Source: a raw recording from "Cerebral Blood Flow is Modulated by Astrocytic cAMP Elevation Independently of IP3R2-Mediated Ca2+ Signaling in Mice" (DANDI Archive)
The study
The authors ask whether a rise in cAMP in mouse cortical astrocytes, made with the blue-light-driven enzyme bPAC, changes blood vessel diameter, and whether that needs calcium release through the IP3 receptor type 2 (IP3R2). Knockout and wild-type mice, startle and whisker stimulation serve as comparisons.

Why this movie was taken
It is one of several startle-session recordings from IP3R2 knockout and wild-type mice, collected to compare astrocyte calcium with and without the receptor. This is a 14-week male knockout; the same animal was also filmed in a bPAC light-pulse session. No blue light is listed here. Somatosensory cortex is seen from above with a one-photon macroscope. Left: fluorescence of a red astrocyte calcium indicator (brighter when calcium rises; vessels dark). Right: smoothed change from the first 30 s, mid-grey none, black -5%, white +5%, each pixel's slow trend removed, so slow drifts may be hidden. Each frame averages 10 raw frames taken at 5 Hz, about 2 s per frame, 0 to 370 s. Startle times are not stored and the scale is unknown. Single cells are not resolved; motion is uncorrected, and blood volume and movement also change brightness.

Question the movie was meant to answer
Does astrocyte calcium fluorescence change across the cortex during a startle session in a mouse lacking IP3R2, and if so when and where?

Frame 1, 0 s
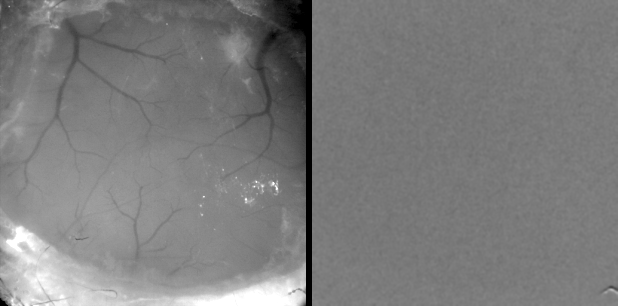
The astrocytes of this somatosensory cortex are at rest, as far as the population signal can show: the change map is almost uniformly mid-grey across the window, with no patch or vessel standing out. Because this frame belongs to the 30 s reference period, that flatness sets a starting level and says nothing about absolute calcium.

The diffuse glow comes mainly from many overlapping astrocytes and their fine processes carrying the red calcium indicator. Branching surface vessels cross it as dark trees because blood lacks indicator and haemoglobin absorbs light. Astrocyte endfeet wrap vessels within the tissue, placing these cells between neurons and blood supply. The small cluster of bright spots may be strongly labelled cells or autofluorescent deposits; the frame cannot tell.

In wild-type mice, startle is known to make locus coeruleus axons release noradrenaline widely. Astrocytic alpha-1 receptors then act through Gq and phospholipase C to make IP3, which opens IP3R2 on the endoplasmic reticulum, and calcium rises across much of cortex within seconds. This knockout lacks that main release channel, so the session tests what remains, such as calcium entry through the plasma membrane or release through other IP3 receptors. Vessel dilation could also dim the signal by adding absorbing blood.

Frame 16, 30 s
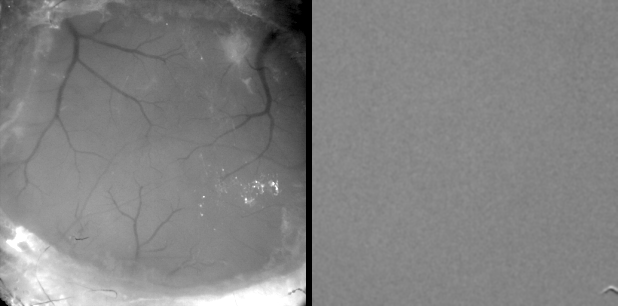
The astrocyte population stays near its resting calcium level through the reference period. The whole field drifts lighter by about half a percent between 0 and 30 s, nearly evenly across the cortex and in single steps of up to 0.3%. No patch of cortex brightens or spreads, so there is no sign of a coordinated calcium rise.

The blood vessels are less still. The large surface vessel tree at the left darkens faintly along its upper trunk at about 10 s, brightens along its trunk and branches by about 0.2% against the adjacent tissue at 20 s, loses this trace by 24 s and brightens again more weakly at 26 to 28 s. The surrounding tissue does not follow this pattern. Varying amounts of haemoglobin in the vessel would do this: more blood, or less oxygenated blood, absorbs more light. The thick, dark trunk suggests a vein, so spontaneous vasomotion upstream in arteries, common in awake mice, may be showing itself passively here. Slight brain movement could contribute, and endfoot calcium cannot be excluded. The traces are too brief to read as a startle response.

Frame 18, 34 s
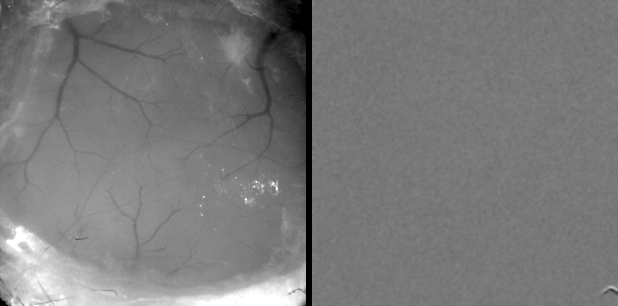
The astrocytes show no coordinated calcium rise just after the reference period. Instead, the whole change map slips from marginally above baseline at 30 s to marginally below it at 34 s, a total fall of well under 1%. The darkening is nearly even across the cortex, the vessels and the bright rim outside the exposed tissue. Astrocyte calcium or cortical blood volume should change mainly within living cortex, with some pattern around vessels, so a small shift in illumination or detection is the likelier cause, though a weak widespread increase in absorbing blood cannot be ruled out.

At 32 s the left surface vessel is faintly traced as a slightly darker line, then fades by 34 s. This is near the noise, so it adds little to the earlier suggestion of vasomotion. With no startle time stored, this quiet interval cannot yet be counted as a failure to respond without IP3R2.

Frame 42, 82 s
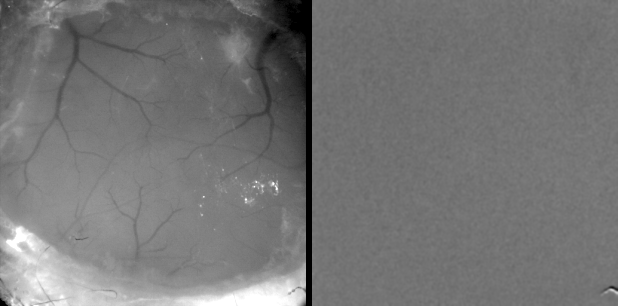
The cortex changes as a whole shortly after 34 s, still without any local or spreading calcium rise. At 36 s the image shifts slightly sideways, as debris at the window edge shows, and cortex and rim dim together by about 0.4%. This looks like a small movement of the head or brain. The tissue then partly recovers at 38 s, and until about 64 s the cortex stays 0.15 to 0.3% brighter than the lower rim. That difference is gone by 72 s.

Two thin, pale vessels running from the lower-left edge of the cortex toward its centre are slightly lighter than their flanks from 40 to 48 s, while the large dark trees hardly change. They are probably pial arteries, and brief narrowing would leave less absorbing blood in them and in the tissue. This would fit arousal, but the displacement at 36 s outlasts these seconds and could contribute to both signs. The faint darkening near the lower left lies over the rim, so it marks this contrast between cortex and rim and is no evidence of falling astrocyte calcium.

The large vessel on the right is faintly darker along its trunk at 66 s and lighter at 74 s, a brief change in absorbing blood with little counterpart in the tissue. Small calcium events confined to fine processes could still occur and be averaged away at this resolution.

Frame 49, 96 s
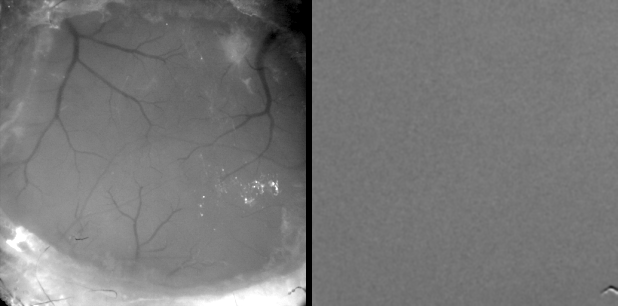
The cortex brightens for a moment and the surface vessels answer about 2 s later, twice in this interval. At 84 s the tissue lightens by 0.4%, about three times as much as the rim. By 86 s it has dropped by about 0.5% and the left and right vessel trees are darker along their trunks, the left tree along its branches too. The traces are gone by 88 s. A second lightening of 0.4% at 90 s is followed by weaker dark traces at 92 s, which disappear by 94 to 96 s.

Because separate trees darken together, a shared cause is likelier than independent vasomotion in each vessel. A brief rise in absorbing blood across the pial network could do this, perhaps driven by spontaneous arousal, a body movement or blood pressure. A small movement of the brain or change in focus would also affect both trees at once, and these traces, below 0.2%, cannot separate the two on their own.

The tissue lightening is diffuse, has no focus and lasts only one frame, so it gives little support for an astrocyte calcium rise, which would usually persist for seconds. Its strength over living tissue argues against illumination alone. Without startle times, neither episode can be tied to a stimulus.

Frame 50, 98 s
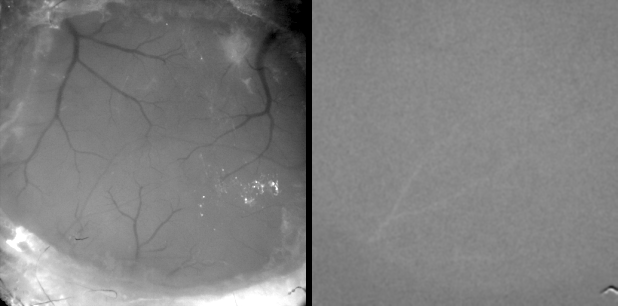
The fine vessels that hinted at a change at 40 to 48 s now lighten clearly. Two thin branches meet near the lower-left edge of the cortex and run up and across toward its centre, flat at 96 s and about 0.25% brighter than the adjacent tissue by 98 s. The large dark trees stay almost untraced. Brain movement should affect their sharper edges most, so this selective pattern argues for a change in these vessels.

They are probably pial arteries, which look paler because oxygenated blood absorbs less red light; the dark trees are then more likely veins. Brief arterial narrowing, which leaves less absorbing blood, fits best. Noradrenaline during arousal could cause this, but no startle time is stored. An endfoot calcium rise along the same vessels would look similar.

The cortex also lightens, by about 0.7%, against about 0.4% over the rim. Less blood or a weak, widespread astrocyte calcium rise could contribute, but a single frame cannot establish either. In mouse cortex carrying a fluorophore that ignores calcium, the start of running alone brightened the signal by about 1% (PMC12119086), so a change of this size needs no calcium.

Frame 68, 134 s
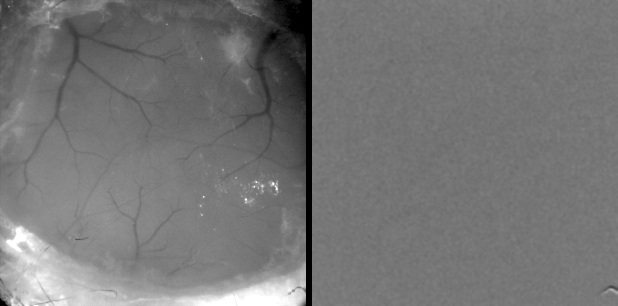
The large veins respond within 2 s of the cortical lightening. At 100 s both large trees darken along their trunks and branches, by about 0.2% against the adjacent tissue, and the lower tree follows faintly. The traces weaken but persist to 110 s and are gone by 112 to 116 s, while the probable arteries stay light. Vessels of opposite sign in the same frames are hard to get from movement or refocusing, so blood is the likelier source. Arterial narrowing would slow flow and leave venous blood less oxygenated, hence more absorbing of red light; a flinch that fills the veins by pressure would act faster and could start it.

The cortex stays weakly brighter than the lower rim from 98 to 120 s, at 0 to 0.4% above baseline, then drops back at 122 s and lies about 0.4% below baseline by 134 s. It has no focus or spreading front, so it could be a weak astrocyte calcium rise through routes other than IP3R2, or simply less absorbing blood.

The vessels then reverse. The left and right veins are slightly light at 122 to 130 s, most clearly the left tree at 126 s, and the probable arteries turn marginally dark. Arteries widening again and sending more oxygenated blood to the veins would do this. Trend removal may shape the late tissue dip.

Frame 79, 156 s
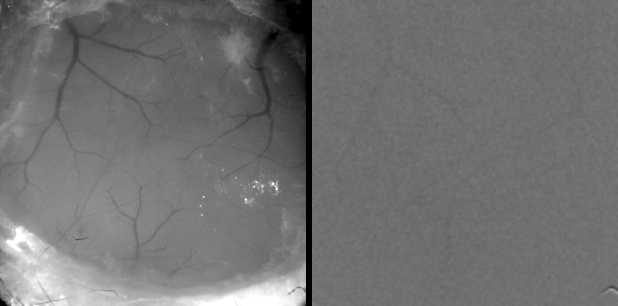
The vessels first hold the reversed state that followed the last episode. To about 146 s the right vein, and the left one more weakly, remain slightly lighter than the adjacent tissue, and the probable arteries are marginally darker. Wider arteries delivering more oxygenated blood to the veins would fit, although each frame alone is near the noise.

The astrocytes still show no coordinated calcium rise. The cortical signal sinks slightly further below baseline between 134 and 152 s, to about 0.8%, and lies near 0.7% below at 156 s. The middle and lower cortex are marginally darker than the upper part at 142 to 148 s, but no patch has a clear edge or spreads, so a local fall in astrocyte calcium is not supported. More blood in the tissue could dim it, as could illumination or trend removal.

From about 150 s the veins turn slightly dark: the left tree's oblique branch is traced at 152 s, and by 156 s its trunk and lower branch are too, with weaker hints in the right and lower trees. Unlike the episode at 100 to 110 s, the arteries do not lighten and the tissue is dim. Slightly more, or less oxygenated, venous blood would fit without arterial narrowing, and slight brain movement remains possible.

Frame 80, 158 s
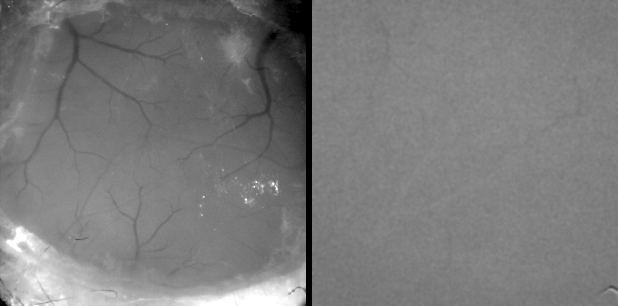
The pattern first seen at 98 to 110 s seems to be returning, about a minute later: cortex and probable arteries lighten while parts of the veins darken. Within 2 s the cortex moves from slightly below baseline to slightly above it, a rise of roughly 1%. The probable artery running from the lower left toward the centre is faintly lighter than its surroundings, while the right vein's trunk and inner branch, and the left vein's upper trunk, are traced darker. The left tree's oblique branch, dark at 156 s, has faded.

A second brief arterial narrowing, perhaps with arousal, would fit, and recurrence makes chance noise less likely. It could follow a repeated stimulus, but no startle time is stored. Brain movement could still produce some vein traces. The rise is diffuse, with no focus or front, so one frame cannot separate reduced blood absorption or brighter illumination from a weak astrocyte calcium rise independent of IP3R2.

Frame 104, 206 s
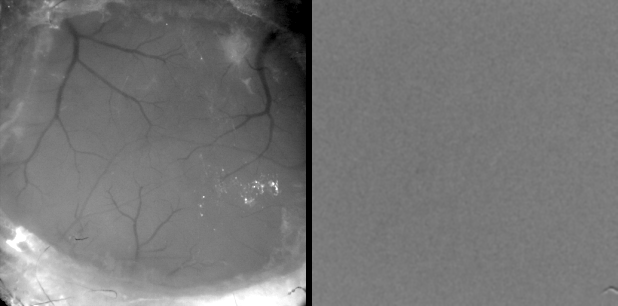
The veins give the main event here, immediately after the second lightening. At 160 s the left, right and lower trees darken along trunks and branches, by about 0.3% in the two large trees, while one probable artery stays lighter than its flanks. The cortex has dropped by about 0.5% in the same 2 s. The traces cross the window in many directions without pale edges, so sideways movement explains them poorly, and an artery of opposite sign argues against refocusing. A quick rise in absorbing venous blood, with the arteries narrowed, fits best.

The dip only interrupts the episode. By 162 s the cortex is back above baseline, and it is brightest at 164 to 168 s, though only 0.2 to 0.3% above it. The large veins stay weakly dark until about 170 s, with a second accent at 166 s, and the tissue remains light for longer. It nears baseline by 180 to 190 s and is about 0.3% below it by 206 s. By then the probable artery near the centre is faintly darker, a hint near the noise that would fit re-widening and more absorbing blood.

A weak, slow astrocyte calcium rise independent of IP3R2 could still contribute to the bright phase, but no focus or spreading front supports it. Recurrence suggests repeated arousal or stimulation, though slow spontaneous vascular oscillation remains possible.

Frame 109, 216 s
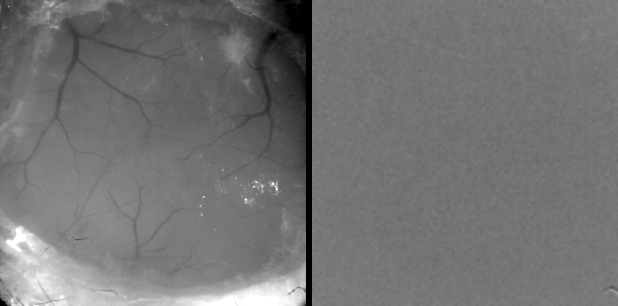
The astrocyte population stays quiet after the second episode, with no local or spreading calcium rise. The cortex sinks slowly from about 0.3% below baseline at 206 s to 0.5% below at 216 s. The fall is gradual and has no edge, and the rim follows more weakly, so it does not show astrocyte calcium falling.

The probable central artery stays marginally darker than its surroundings through these frames, while the right vein is if anything slightly lighter. Each value is near the noise, but together they resemble the reversed vessel state that followed the first episode. Arteries that have widened again, with more absorbing blood in the tissue and better oxygenated blood in the veins, would produce this combination and the dimming.

Illumination or the trend removal could also shape the dip. Without startle times, this quiet stretch may simply be a gap between stimuli, so it says little about what IP3R2 loss removes.

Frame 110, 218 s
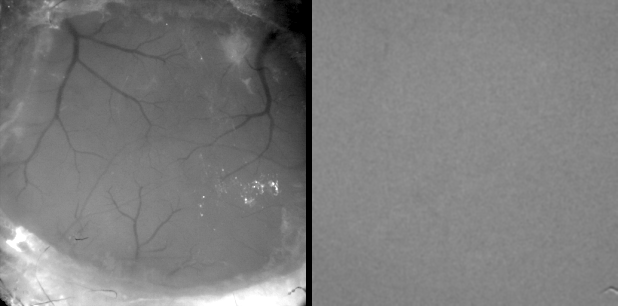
The cortex lightens again between 216 and 218 s, by about 0.85%, in what looks like the start of a third clear episode. Its onset comes about 60 s after the one at 158 s, which itself came 60 s after the one at 98 s, and the weaker change at 38 s fits the same spacing. Such regularity points to a timed trigger, probably the startle, and weakens slow spontaneous vascular oscillation as an explanation. Still, no stimulus times are stored, and a periodic change in illumination could keep the same rhythm.

The rise is diffuse, about half as strong over the lower rim, with no focus or front. That difference is more than an even change in illumination would give. The probable artery is not clearly lighter this time, and only the left vein's upper trunk is perhaps faintly darker, so arterial narrowing has less support here than before. Without IP3R2, a small astrocyte calcium rise through another route remains possible, but reduced blood absorption would look much the same, and one frame cannot separate them.

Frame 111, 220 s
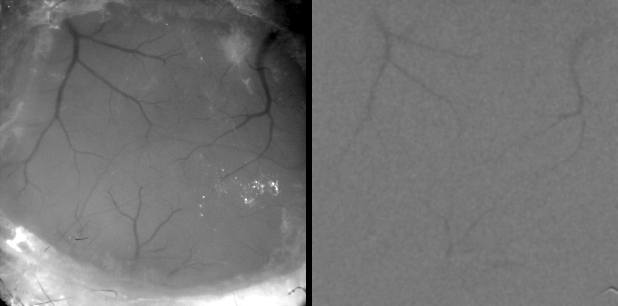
Blood in the surface veins, not astrocyte calcium, dominates this frame. By 220 s the left, right and lower trees darken together along their trunks and many branches, by about 0.25% in the two large trees, much as they did at 160 s. The traces are dark along vessels running in different directions, without obvious paler flanks, so sideways brain movement explains them poorly. A brief rise in venous blood volume, or less oxygenated blood, fits better, perhaps with arousal or the pressure of a flinch; a small focus change remains possible.

The cortical lightening at 218 s has already reversed, falling by about 0.7% to slightly below baseline. The same quick drop about 2 s after the onset interrupted the second episode, where the cortex then recovered, so this dip does not show that the episode is over. The dimming is larger over the cortex than over the rim, about 0.4% there, so extra absorbing blood explains it better than illumination alone. It is no evidence of astrocyte calcium falling.

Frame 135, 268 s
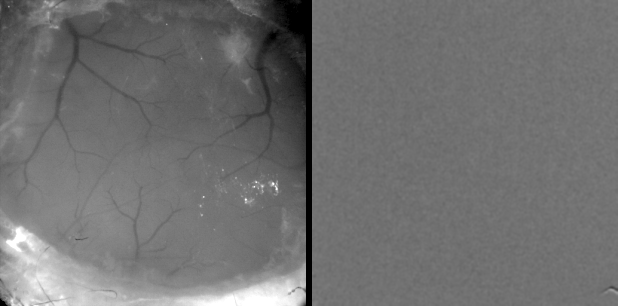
The venous change at 220 s was brief, and the third episode resumes after it. All three trees have lost their dark traces by 222 s, with only a weak return in the large trees at about 226 s. This is what a short-lived rise in absorbing venous blood would look like, though a momentary focus change would also recover this fully.

The cortex rebounds to about 0.2% above baseline at 224 s, when it again stands out from the lower rim, and fades to just below baseline by 228 s. This bright phase is weaker and shorter than in the first two episodes. The tissue then sinks slowly to about 0.6% below baseline by 268 s, with one dip at 254 s shared equally by cortex and rim and therefore likely to be illumination. The right vein is slightly light at 240 to 256 s, as veins were in the tail of the first episode.

The late dimming has no edge, focus or vessel pattern, so returning blood volume, illumination or trend removal explain it at least as well as falling astrocyte calcium. Astrocytes without IP3R2 still show no coordinated calcium rise.

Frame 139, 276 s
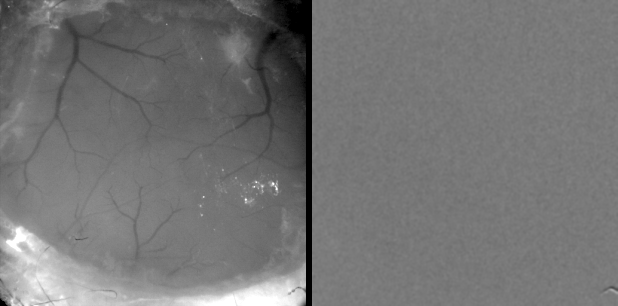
The veins darken for a moment at 272 s. The left tree's oblique branch is clearest, with its upper trunk, the right tree's trunk and inner branch, and the lower tree also faintly traced; hints are present at 270 s and all are gone by 274 s. A brief pulse of extra or less oxygenated venous blood would do this. The change is below 0.1% in the large trees, about a third of that at 220 s. Because vessels running in several directions darken together, a sideways movement along one axis explains it poorly, although slight movement or refocusing cannot be excluded at this size. It may be a small spontaneous arousal, since it is not followed by any change in the tissue.

The cortex recovers part of its earlier dip, rising unevenly by about 0.3% from 268 to 276 s and staying slightly below baseline. The recovery is nearly even across cortex and rim, with no patch or front, so it is not evidence of an astrocyte calcium rise. It does not mark a new episode.

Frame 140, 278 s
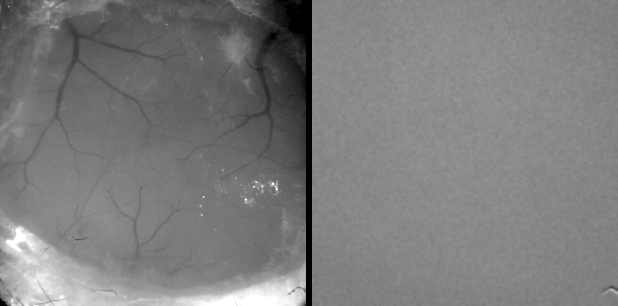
The cortex brightens abruptly again between 276 and 278 s, by about 0.7%, moving from just below baseline to about 0.45% above it. The clear onsets now fall at about 98, 158, 218 and 278 s. A fourth step at the same 60 s spacing makes a timed trigger, probably the startle, much more likely.

What brightens is less certain. The rise is diffuse, less than half as strong over the lower rim, with no focus or front. Neither the probable artery nor the veins are clearly traced, so visible vessel narrowing is not needed to start the step, and brain movement is a poor explanation. A small, synchronous astrocyte calcium rise that bypasses IP3R2 could do this, as could less blood in unresolved capillaries. A timed change in illumination could account for the part shared with the rim but not easily for the difference. Whether the brightness lasts, as it did after 98 and 158 s, cannot be judged from this one frame.

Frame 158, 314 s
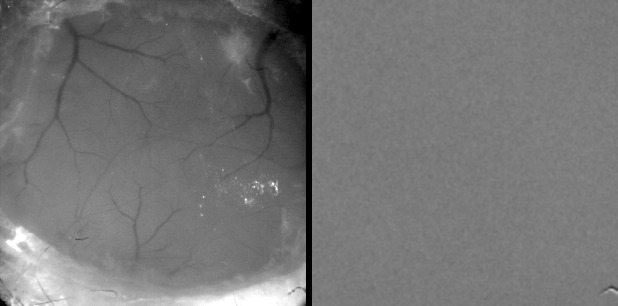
The veins darken sharply at 280 s, right after the cortical step. The left, right and lower trees are traced along trunks and branches, by 0.2 to 0.3% in the two large trees, and in the same frame the probable artery from the lower left toward the centre is lighter than its flanks. Opposite changes in the two kinds of vessel are hard to get from brain movement or refocusing. Narrowed arteries with more, or less oxygenated, blood in the veins fit best; noradrenaline released during arousal could narrow the arteries, and a flinch could fill the veins. Veins following a cortical lightening by 2 s has now happened after every clear onset.

The cortex falls by about 0.5% with the veins, to just below baseline, and then completes a fourth episode. It rebounds to nearly 0.4% above baseline at 284 s, stays lightly raised to about 300 s and lies about 0.2% below baseline by 314 s. The artery remains faintly light at 284 s, and the veins turn slightly light at 304 to 310 s, as in the tails of earlier episodes.

The artery's selective change and the weaker response over the lower rim argue against illumination alone. Less absorbing blood fits best, but a weak IP3R2-independent calcium rise could also decay this slowly. No focus or spreading front appears.

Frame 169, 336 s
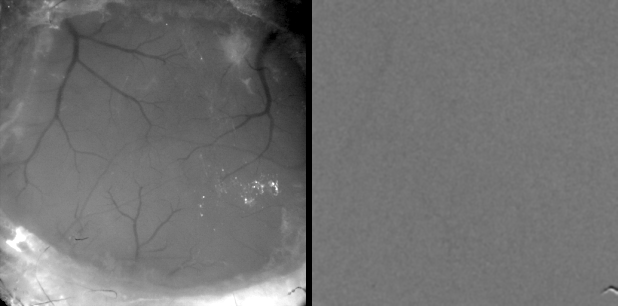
The cortex settles into the same quiet phase that followed the earlier episodes, and the astrocytes show no coordinated calcium rise. After a slight lightening at 318 s, the signal sinks through 324 and 328 s and stays below baseline by well under 1% at 332 to 336 s. The dimming is nearly even, with no patch or front. Slowly returning blood volume, illumination or trend removal explains it at least as well as falling astrocyte calcium.

The left vein, probably carrying slightly more or less oxygenated blood, becomes faintly darker along its trunk at 336 s, having been untraced at 332 s. The right tree does not clearly follow, so slight brain movement is an equal candidate. A similar venous trace appeared at 156 s, just before the cortex brightened. If the 60 s rhythm holds, another step is due near 338 s, making that a direct test of a timed trigger; nothing has brightened yet.

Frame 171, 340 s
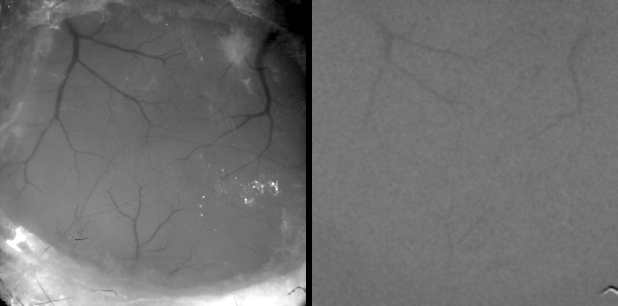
The cortex brightens at the predicted time, which strongly supports a timed trigger, probably the startle. Between 336 and 338 s it moves from just below baseline to just above it, by about 0.6%, 60 s after the previous onset. The rise is diffuse and almost absent over the lower rim, so a change in illumination does not explain it. Neither arteries nor veins are clearly traced yet.

By 340 s the tissue is back below baseline, having lost all of this gain, while the left and right veins darken by about 0.2% along trunks and branches and the lower tree follows faintly. This repeats the sequence at 100, 160, 220 and 280 s, so the venous event belongs to the response to the trigger. Arousal, or pressure from a body flinch, could add absorbing venous blood and dim the tissue. The rim dims too, by about 0.3%, so slight movement or a small focus change may contribute here.

Startle-evoked astrocyte calcium signals in wild-type mice usually last many seconds. The one-frame brightening is therefore more likely to be vascular, but extra venous blood could mask a weak calcium rise beneath it, so this reversal does not rule one out.

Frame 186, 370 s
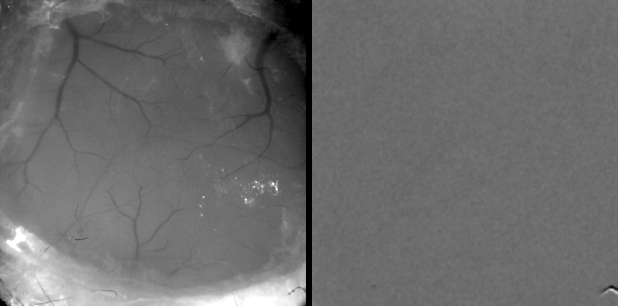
The cortex completes its fifth clear episode after the brief venous darkening, but weakly. The tissue recovers part of the dip from 340 s and lies between 0.35% below baseline and baseline at 344 to 352 s. It never rises clearly above baseline, although it is brighter than the lower rim, which lags until about 346 s. It then settles near 0.3% below baseline through 362 to 368 s. The dip at 340 s therefore only interrupted a slower bright phase, probably as venous blood or a flinch briefly dimmed the tissue.

The veins are mostly untraced from 342 s. At 370 s cortex and rim fall together by about 0.4 to 0.5%, to nearly 0.8% below baseline, in one frame. Such an even step is likelier to be illumination than biology. The probable artery is faintly darker in the same frame, as at 206 s, which would fit re-widening, but one frame near the noise cannot show it.

Across the session, this knockout shows small, diffuse changes every 60 s, probably startle-locked, without a focus or spreading front. Each clear onset is followed about 2 s later by darker veins, often with lighter arteries. Vascular absorption explains this best. A weak IP3R2-independent calcium rise remains possible.

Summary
Astrocyte endfeet wrap cortical vessels. In wild-type mice, startle-released noradrenaline acts through IP3 and IP3R2 to raise astrocyte calcium widely. In this knockout, the astrocytes showed no local or spreading calcium rise. Instead the whole cortex brightened by 0.6 to 0.85% within 2 s at about 98, 158, 218, 278 and 338 s, a 60 s spacing that suggests timed startles. A weaker change at 38 s, with a small displacement of the brain or head just before it, fits the same rhythm.

Each clear episode had the same order. The step came first. About 2 s later, at 100, 160, 220, 280 and 340 s, separate venous trees darkened together by 0.2 to 0.3% and the tissue lost part or all of its gain. The cortex then recovered and stayed weakly bright, for roughly 20 s or more after 98, 158 and 278 s and only briefly or faintly after 218 and 338 s, before sinking below baseline. Probable arteries lightened while the veins darkened, most clearly at 98 to 110, 160 and 280 s, fitting arterial narrowing with more, or less oxygenated, venous blood. Vessel changes of opposite sign argue against movement or refocusing. In the tails of some episodes the vessels weakly reversed. Vascular absorption explains most of this best, but a weak calcium contribution remains possible.

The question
The movie answers this partly. The indicator's fluorescence does change: diffusely, by less than 1%, at the five times above and weakly at 38 s, and more over living cortex than over the lower rim, where the step is half as large or less at most onsets. No focus or spreading front appears.

The 276 and 278 s frames show a clean step, the 98 s frame shows the arteries, and the 160 and 280 s frames show the veins. The 216 and 276 s frames show the quiet state between episodes. The dip at 370 s is shared by cortex and rim and is probably illumination.

The movie cannot show that the change is astrocyte calcium. In mouse cortex carrying a calcium-insensitive fluorophore, the start of running alone brightened the signal by about 1% (PMC12119086). Nor do the recordings show a response lost without IP3R2. Two other knockouts step at the same session times, by 0.5 to 0.6% on average over the six times, against 0.7% here. Of two wild-type animals, one steps by 0.4%, with a clearly lightened vessel, and the other by only about 0.1%. The matching times make a protocol trigger very likely, and the brightening evidently does not need IP3R2. Two older wild types are too few to say what the receptor adds. In moving mice, its loss strongly reduces, but does not abolish, astrocyte calcium events seen by two-photon imaging (PMC12293227), and such small residual events would be lost here.

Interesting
1. Probable arteries lighten selectively as the veins darken. This could mean noradrenergic narrowing that does not need IP3R2, or endfoot calcium. I am fairly sure of the pattern, since it recurs across episodes, and unsure of the cause. Two-photon diameter and endfoot calcium imaging, with and without an alpha-1 blocker, would separate them.

2. Venous trees darken about 2 s after every clear brightening step. A flinch raising venous pressure, or a change in oxygenation, could do this; smaller events at 86 and 92 s, outside the rhythm, suggest that spontaneous arousal can too. I am confident that it is locked to the trigger and moderately confident that it is blood. Body video and two-wavelength reflectance would test it.

3. The five steps are of similar size, with no clear decline. If they are startle-evoked, the fast vascular response habituates little, although the bright phase that follows varies. I have low confidence, given the small signals. Stimulus logs, pupil tracking, unstimulated trials, a calcium-insensitive red fluorophore and more wild-type littermates would test this.

